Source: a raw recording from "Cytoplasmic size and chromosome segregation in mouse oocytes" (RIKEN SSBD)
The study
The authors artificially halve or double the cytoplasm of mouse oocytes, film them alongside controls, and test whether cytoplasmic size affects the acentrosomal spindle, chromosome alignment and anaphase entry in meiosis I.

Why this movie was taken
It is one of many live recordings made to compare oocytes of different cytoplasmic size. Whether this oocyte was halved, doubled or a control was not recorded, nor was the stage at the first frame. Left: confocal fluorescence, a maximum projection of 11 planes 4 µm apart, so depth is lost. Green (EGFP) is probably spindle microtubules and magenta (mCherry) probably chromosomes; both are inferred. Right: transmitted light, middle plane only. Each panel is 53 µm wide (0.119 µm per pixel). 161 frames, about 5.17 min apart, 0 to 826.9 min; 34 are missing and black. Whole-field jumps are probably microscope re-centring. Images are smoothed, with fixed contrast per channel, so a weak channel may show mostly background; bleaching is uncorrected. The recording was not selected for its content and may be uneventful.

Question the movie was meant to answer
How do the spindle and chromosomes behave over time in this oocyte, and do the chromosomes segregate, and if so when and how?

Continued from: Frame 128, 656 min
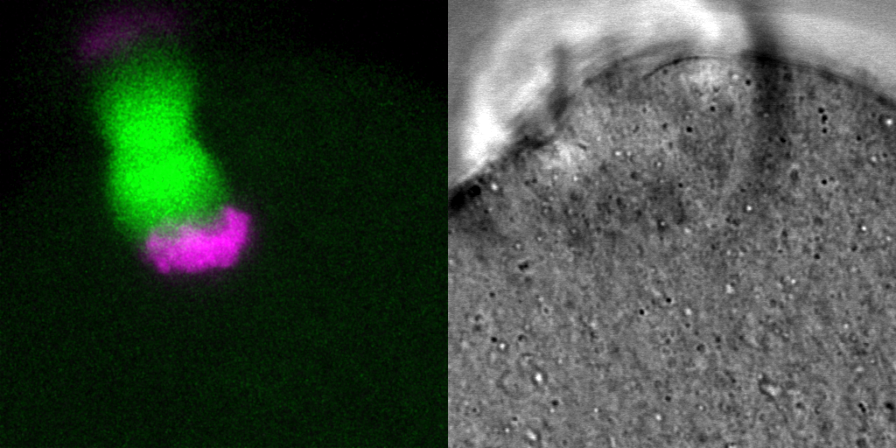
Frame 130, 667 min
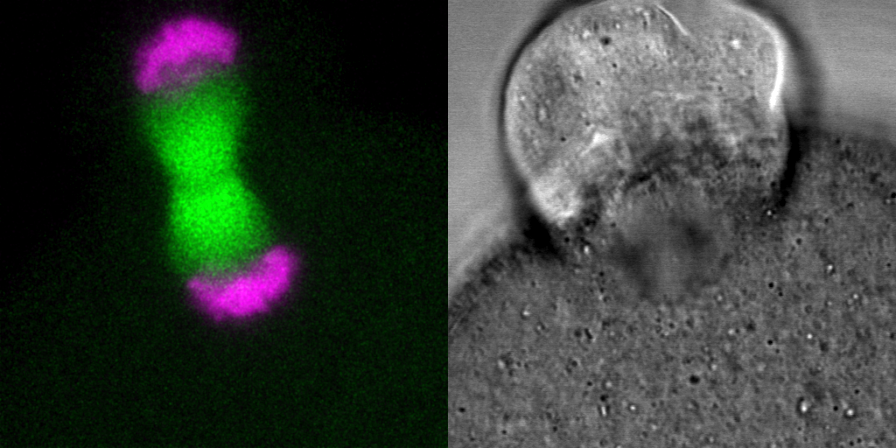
The oocyte is in late anaphase I or early telophase and has delivered one chromosome set into the polar body. The outer set is now as bright as the inner one and lies well within a granular, sharply outlined polar body about 33 µm wide. The retained set caps the spindle's inner end, beside an organelle-poor zone where microtubules probably exclude granules. No chromatin lags visibly between the sets, although faint stragglers could be hidden.

The spindle lengthens only modestly, from about 26 to 29 µm between sets, which is consistent with slowing anaphase B or reduced tilt. Its waist sharpens from about 10 to 8 µm and sits near the polar-body base, as expected if a contractile ring is squeezing the central spindle. Deep clefts flank the base, but they are still some 28 µm apart in the middle plane and no closed furrow is seen, so abscission is not shown.

The protrusion's apparent flattening at 651 minutes was therefore mainly a change of optical plane, rather than relaxation.

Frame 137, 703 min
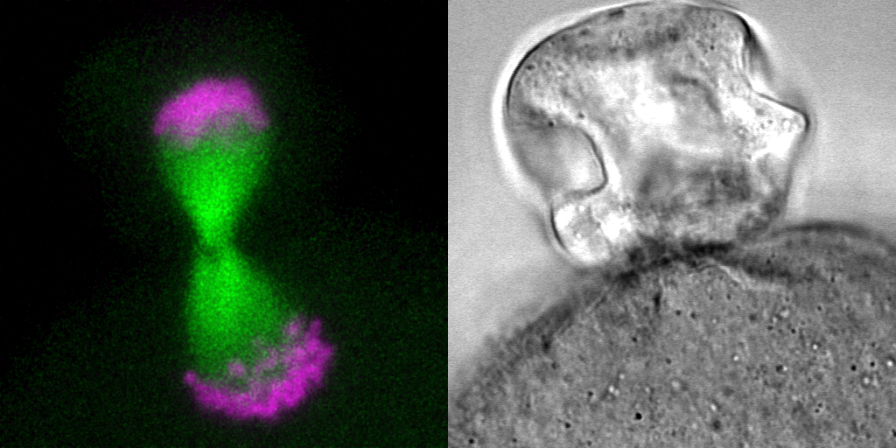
The oocyte is in telophase I and closing the bridge to its polar body. Its microtubules have been squeezed into an hourglass: the waist narrows from about 8 to 3.5 µm, mostly by 698 minutes, while the chromosome sets separate only slightly further, from about 29 to 32 µm. A contractile ring compacting the central spindle would explain this. A thin EGFP-poor line across the waist may be dense midbody material that excludes the label. A dark, nearly continuous border now lies between the polar body and the oocyte cortex, which supports deep furrowing, but EGFP still spans it, so abscission is not shown.

The retained set loosens from 698 minutes into an arc about 18 µm wide, with many condensed bodies separable again, while the outer set stays compact. No nucleus forms, as expected if chromosomes pass directly toward meiosis II. No lagging chromatin is visible in the waist. The polar body keeps changing shape, probably through cortical contractility, though shifts in the middle plane contribute.

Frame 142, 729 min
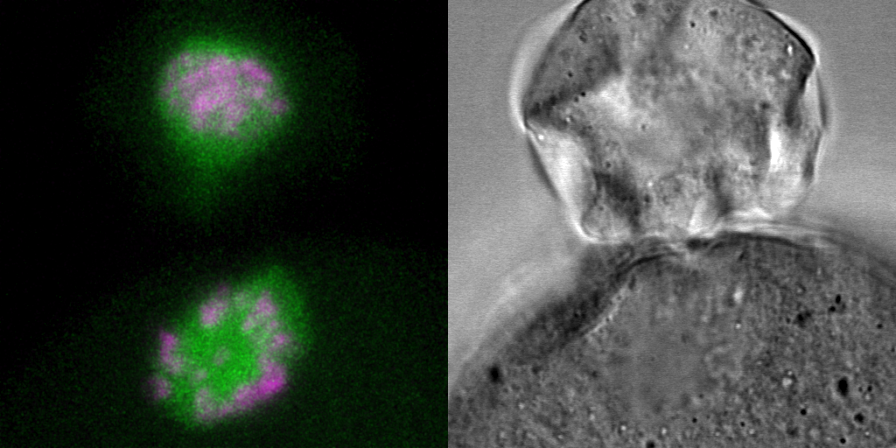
The oocyte has dismantled the microtubule bridge to its polar body and is reorganizing toward meiosis II, about 100 minutes after anaphase onset. The hourglass waist pinches to almost a point by 708 minutes. A gap in EGFP then opens, to roughly 5 µm at 713 and 8 µm by 729, too wide for a midbody line alone, so central-spindle microtubules have probably depolymerized. This suggests near-complete cytokinesis, but an unlabelled bridge could persist, so abscission remains unproven.

The retained chromosomes change from an arc to separate bodies scattered around a rounded microtubule mass about 18 µm across. They remain condensed, and the organelle-poor zone has no sharp nuclear border. Rising Cdk1 activity and microtubule growth around chromosomes would explain early prometaphase II; no bipolar axis is clear yet.

The polar-body set loosens into a dimmer, lumpy mass, now surrounded by EGFP. It may be making its own array, though tilt could contribute. No lagging chromatin is visible between the cells.

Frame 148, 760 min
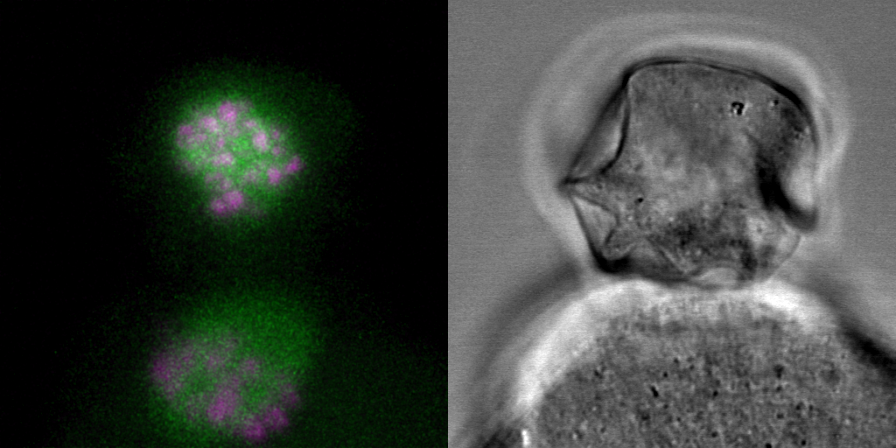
The oocyte is in early prometaphase II, and its polar body is following a similar course rather than forming a nucleus. The polar-body chromosomes, still a dense, lumpy mass at 734 minutes, spread apart from 739 and by 760 are compact bodies scattered over an EGFP-rich array about 15 µm wide. Enough Cdk1 activity probably persists there to keep chromatin condensed, and chromosome-driven nucleation probably builds the microtubules. Roughly 20 bodies are distinguishable there, and 22–26 in the retained set at 734–744 minutes. Both are minimum counts because bodies overlap. The same counting finds only 12–16 after meiosis I in three other oocytes of this study, where 20 are expected, so this again favours two chromosome sets.

The retained set stays condensed and scattered, much of it around the surface of its microtubule mass, which rounds up by 739–744 minutes. Outward pushing before bipolar sorting, as seen in meiosis I, would explain this. No axis or plate forms. Its later dimming and blurring coincide with defocus of the oocyte border, so disassembly need not be invoked.

No EGFP bridge returns, which supports near-complete separation. A small cortical notch beneath the polar body at 734–744 minutes could be a bridge remnant, but abscission remains unproven. The polar body keeps folding, probably through cortical contractility.

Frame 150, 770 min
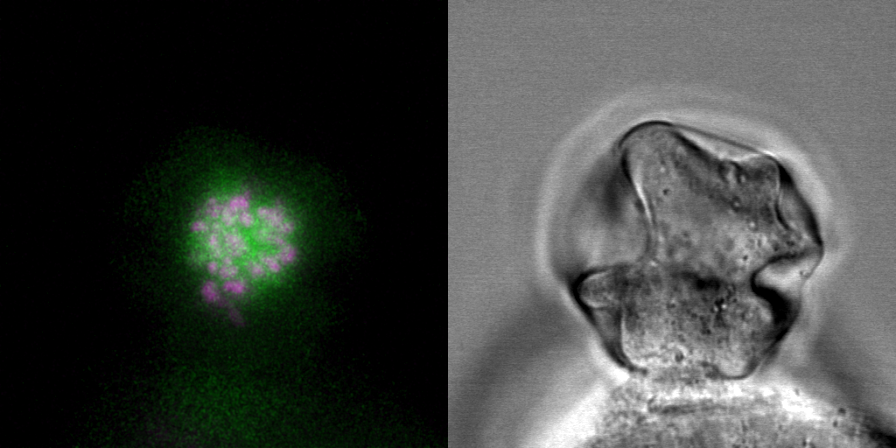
The polar body keeps its chromosomes condensed around a microtubule array and is contracting strongly, while the oocyte's own set can no longer be followed. The polar-body chromosomes gather into a rounder cluster about 13 µm wide, with EGFP brightest in the gaps between them, consistent with continuing chromosome-driven microtubule growth. No plate or bipolar axis is clear, though an end-on array would look similar. A few bodies, already peripheral at 760 minutes, now trail from the oocyte-facing edge, probably unevenly captured chromosomes.

Clefts deepen on both flanks, narrowing the polar body's middle to roughly 12 µm. Cortical actomyosin contraction could do this, although a changed optical plane contributes. The cluster spans this waist without splitting, so a second division is not shown.

The retained set lies largely beyond the field, so its fading is uninformative. Granular material blurs the polar-body base, but no EGFP bridge has reformed; abscission remains unproven.

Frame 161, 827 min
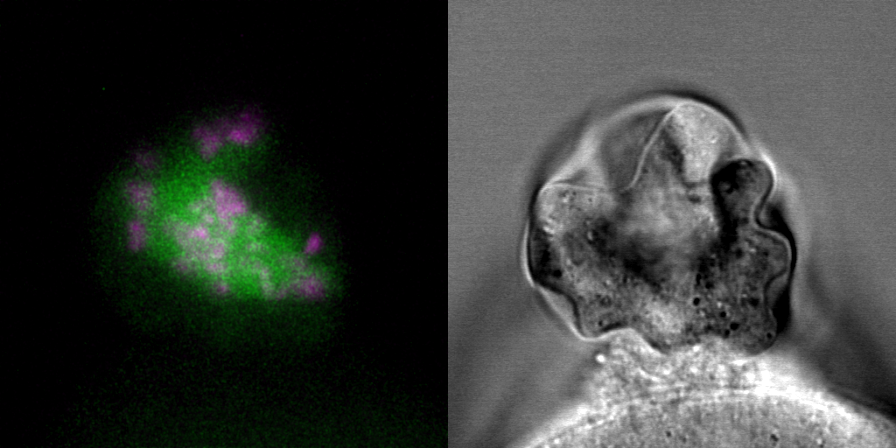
The polar body keeps its chromosomes condensed but fails to organise them, and it does not divide. Its flank clefts have gone by 786 minutes, so the earlier waist was a passing contraction. Meanwhile the rounded microtubule array stretches, from about 13 µm to roughly 22–24 µm by 806 minutes. One chromosome group already lies beyond one end at 786 minutes, before most of this stretching, and the rest are scattered along the array, with no plate or two matched, receding sets. Microtubule growth without balanced attachment probably carries them apart, though a turning array would contribute.

From 817 minutes the outlying group breaks up, and by 827 its pieces lie near the lobes while EGFP becomes broad and blurred, suggesting a loosening array or defocus. Continual relobing of the surface fits cortical actomyosin contractility; early degeneration, common in mouse first polar bodies, is possible, but the cell outline remains intact.

The oocyte thus segregated its chromosomes in anaphase I from about 625 minutes. Its retained set is out of view, so metaphase II and segregation accuracy remain untested.

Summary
This mouse oocyte leaves prophase I, builds a spindle without centrosomes and divides asymmetrically. Probable microtubule-organizing centres stretched over the nuclear surface and dispersed by 103 min. The germinal vesicle broke down between 129 and 140 min, presumably when Cdk1 crossed its threshold. Microtubules then assembled around the condensing chromosomes, forming a continuous mass by 186 min and a broad-poled bipolar spindle by 289 min. Bivalents stretched along its axis, as expected under opposing pulls, and formed a ragged band, tightest at about 8 µm deep around 439–470 min but with stragglers. The spindle meanwhile approached the cortex, rotated and tilted, probably through actin forces or whole-cell rolling.

Chromosome bodies changed abruptly at 620–625 min as the cortex lifted, marking anaphase I. An EGFP-rich central spindle separated the two sets while its axis swung toward perpendicular to the cortex, and one set had entered the polar body by 667 min. The spindle waist narrowed to about 3.5 µm by 703 min, and the bridge lost its EGFP by 729 min. Both sets stayed condensed as microtubules reassembled around them. The polar-body array then stretched and loosened without dividing.

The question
The movie answers this partly: clearly for whether and when chromosomes segregate, less so for how accurately. They segregate in anaphase I from about 625 min, roughly 8 h after nuclear breakdown; three other oocytes of this study took about 7–9 h. The 362 min frame shows stretched, incompletely aligned chromosomes before division. At 636 min two overlapping sets lie at the neck of the forming polar body; by 667 min they cap opposite ends of one spindle, about 29 µm apart, with one in the polar body. No lagging chromatin is visible, but projection could hide it, and chromosomes were not counted reliably. Abscission and metaphase II are not shown. With cytoplasmic size unrecorded in every oocyte, this movie cannot test the size effect, and the local cortical curvature changes too much to reveal it.

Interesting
1. *Two chromosome sets may share one spindle.* Two nucleolus-containing compartments entered one array. Here 30 or more bodies were separable against about 12–19 in three other oocytes counted the same way, chromosomes covered about twice the area, and the spindle was wider (about 20–22 against 14–15 µm). Fusion of two oocytes would explain this. Confidence is moderate to high, because overlap and resolved lobes limit the counts and one of those oocytes also had two nucleolus-like bodies. Kinetochore labelling and chromosome spreads would test it, alongside the manipulation record.

2. *Anaphase may have begun despite incomplete alignment.* Chromosomes lay off the band at 460 min, and the plate looked ragged at 532–548 min. This could mean that attached but misaligned chromosomes satisfy the checkpoint, or that its signal is weak; other mouse oocytes tolerate a few misaligned bivalents (PMC3898714). Confidence is low to moderate, because later near end-on views hide alignment. Finer 3D imaging of kinetochores, Mad2 and securin would test it.

3. *The polar body keeps meiotic activity.* Its chromosomes stayed condensed and spread over a stretching microtubule array. In another oocyte of this study the polar body even formed an elongated spindle with a plate and polar stragglers, so this is not peculiar to this cell. I am confident of the condensation; retained Cdk1 activity is a guess. A Cdk1 sensor, or Cdk1 inhibition after bridge closure, would test it.

